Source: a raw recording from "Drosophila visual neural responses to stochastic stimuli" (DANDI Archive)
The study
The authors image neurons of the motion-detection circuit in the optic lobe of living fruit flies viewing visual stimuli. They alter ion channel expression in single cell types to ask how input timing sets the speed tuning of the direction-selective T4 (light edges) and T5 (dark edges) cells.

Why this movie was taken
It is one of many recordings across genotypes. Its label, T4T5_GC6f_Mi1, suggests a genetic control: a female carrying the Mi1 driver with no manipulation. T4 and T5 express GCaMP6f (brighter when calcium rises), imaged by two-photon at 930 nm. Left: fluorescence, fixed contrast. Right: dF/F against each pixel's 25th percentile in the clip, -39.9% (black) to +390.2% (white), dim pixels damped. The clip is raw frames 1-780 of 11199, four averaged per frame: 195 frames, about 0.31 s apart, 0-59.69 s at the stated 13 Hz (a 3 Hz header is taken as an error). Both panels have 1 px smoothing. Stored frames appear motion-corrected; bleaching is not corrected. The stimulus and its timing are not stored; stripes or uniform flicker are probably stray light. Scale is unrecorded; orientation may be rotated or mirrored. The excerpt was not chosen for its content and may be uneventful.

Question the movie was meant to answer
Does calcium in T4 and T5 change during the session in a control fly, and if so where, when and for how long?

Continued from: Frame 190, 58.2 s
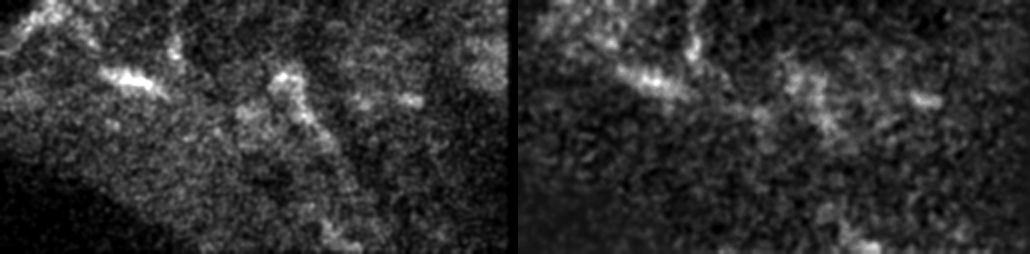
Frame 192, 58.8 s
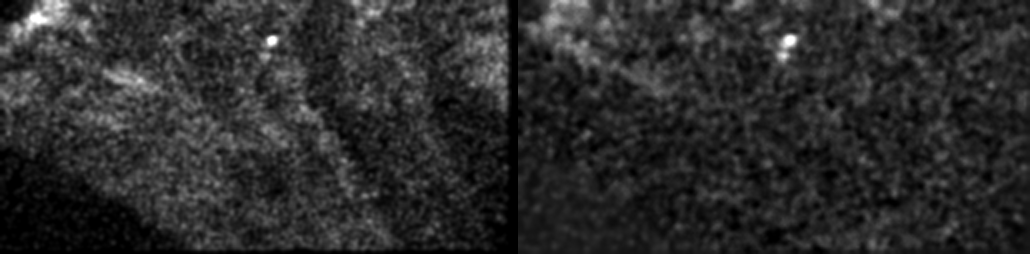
T4/T5 end most of the fifth bout while one small site switches on strongly. The group with the trailing process fades steadily to a faint remnant by 58.8 s. The short forked process and a shrinking spot in the field-edge patch are still active at 58.5 s but lost or weak by 58.8 s. The broad response has therefore lasted about 2.2 s, and the widespread fall suggests that the edge has moved past these columns and calcium was cleared.

Near the far edge, a compact spot appears abruptly at 58.5 s and stays very strong, with a smaller neighbour distinct by 58.8 s. These are probably varicosities or terminals of one neurite. The spot sits where the first bout's late spot did and fires at the same stage, about 48 s later, so it probably belongs to a cell whose receptive field the edge reaches last. Spontaneous firing or chance entry into focus would not repeat at that delay. It also fired strongly in the third bout, but there ahead of the clusters, as expected if the edge came from the other side.

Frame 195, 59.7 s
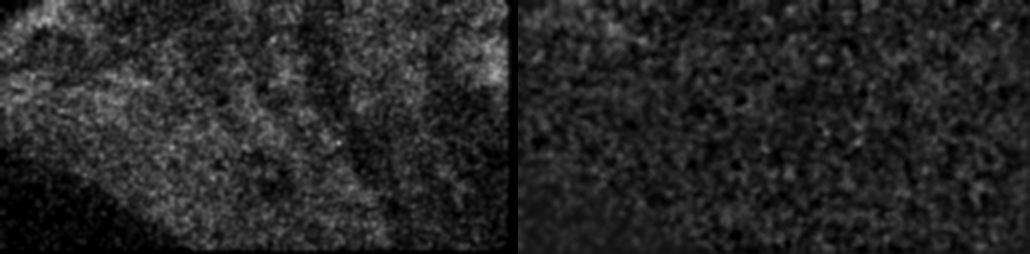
T4/T5 return to rest as the last active site of the fifth bout clears its calcium. The paired spots near the far edge weaken together by 59.1 s, when they look joined as one short segment; they are faint at 59.4 s and lost in noise by 59.7 s. Joining and fading together supports varicosities of one neurite. Decline over about 0.6 to 0.9 s fits a brief burst followed by clearance and GCaMP6f decay. A faint raw point remains in place, so leaving focus is a weaker explanation.

The densely labelled edge loses its dF/F over the same interval, as it did at the end of the first bout, so much of its rise was probably calcium. Single-moment specks there and beside the unlabelled corner do not count. The stray light is still climbing, so the light edge has probably left these columns but not yet finished crossing the screen.

This apparent control fly therefore showed five clear bouts of roughly 2 to 6 s, alternating between rising and falling light. The fifth repeats the first, and the third and fourth partly retrace earlier paths in reverse. A repeating set of light and dark edges moving both ways is much the likeliest drive, although only stimulus records could confirm it.

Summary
T4 and T5 compare light or dark signals from neighbouring points in space and, in other work, send direction-selective output to four lobula plate layers (PMC5582866). Mi1 supplies fast input to T4. In this apparent control fly, GCaMP6f reports calcium in their fine processes, although the label does not separate the two types.

A modest calcium rise near the unlabelled corner peaks at 0.3 s and fades by 1.2 s. The neuropil then alternates between rest and five bouts: about 8.3–11.5 s, 20.9 to about 24 s with sparse activity until 27 s, 32.3–38.2 s, 48.3–50.5 s after a faint flicker at 45.5–46.2 s, and 56.6–59.5 s.

Groups of processes light for a fraction of a second to about two seconds and hand activity to neighbours, as expected if an edge crosses successive columns. Light leaking into the unlabelled corner rises during the first, third and fifth bouts and falls during the second and fourth, so these are probably light edges (mostly T4) and dark edges (mostly T5). The fifth bout repeats the first in the same places and order 48.3 s later, which makes spontaneous activity very unlikely.

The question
Yes: calcium in labelled T4/T5 processes changes repeatedly, in bouts of roughly 2 to 6 s that start about 11 to 13 s apart. The movie answers where, when and for how long well, but only for this minute and one plane. Quiet frames at 18.8 and 40.6 s, with the screen apparently bright, contrast with strong local calcium at 9.5 and 36.3 s, so steady brightness does not hold these cells active. The small, even lift in dF/F at about 12–20 s and 38–45 s includes the unlabelled corner and is probably stray light. Resting structure looks alike throughout, so lasting loss of focus does not explain the silences. The stimulus is inferred, not recorded. The movie cannot firmly assign a site to T4 or T5, or show what Mi1 contributes.

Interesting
1. The activity seems to follow a cycle of about 48 s with four edges: light, dark, light, dark. The second bout shares the first's order where they overlap; the fourth largely reverses the second, and the third partly reverses the first, although its opening edge groups do not reverse. Two directions of motion would explain this. Confidence is high for the repeat and moderate for the reversals. Two other control recordings show the same stray-light schedule and also repeat after about 48 s. Stimulus records and the remaining recording would test it.

2. Places differ in edge polarity. The corner border reaches about 110–180% dF/F when light falls but stays below about 35% when it rises; the elongated process does the opposite (about 110–200% against 45–55%). They could be dendrites of T5 and T4, with shared zones nearer the bands where axon terminals mix. Confidence is high for the difference and low for the anatomy, since a similar border in two other control flies responds more to rising light. Labelling T4 and T5 separately would test it.

3. Direction preference varies between sites. The forked process and the late compact spot respond about equally in the first and third bouts, whereas the first bout's leading cluster falls from 180% to 64% and the far end of the strip across the band responds strongly only in the third. Equal sites may mix cells with different preferences; unequal ones may lie in a single lobula plate layer. Confidence is moderate for the first comparison, because each direction was seen only once or twice. Bars in many directions, with layers marked, would test it.

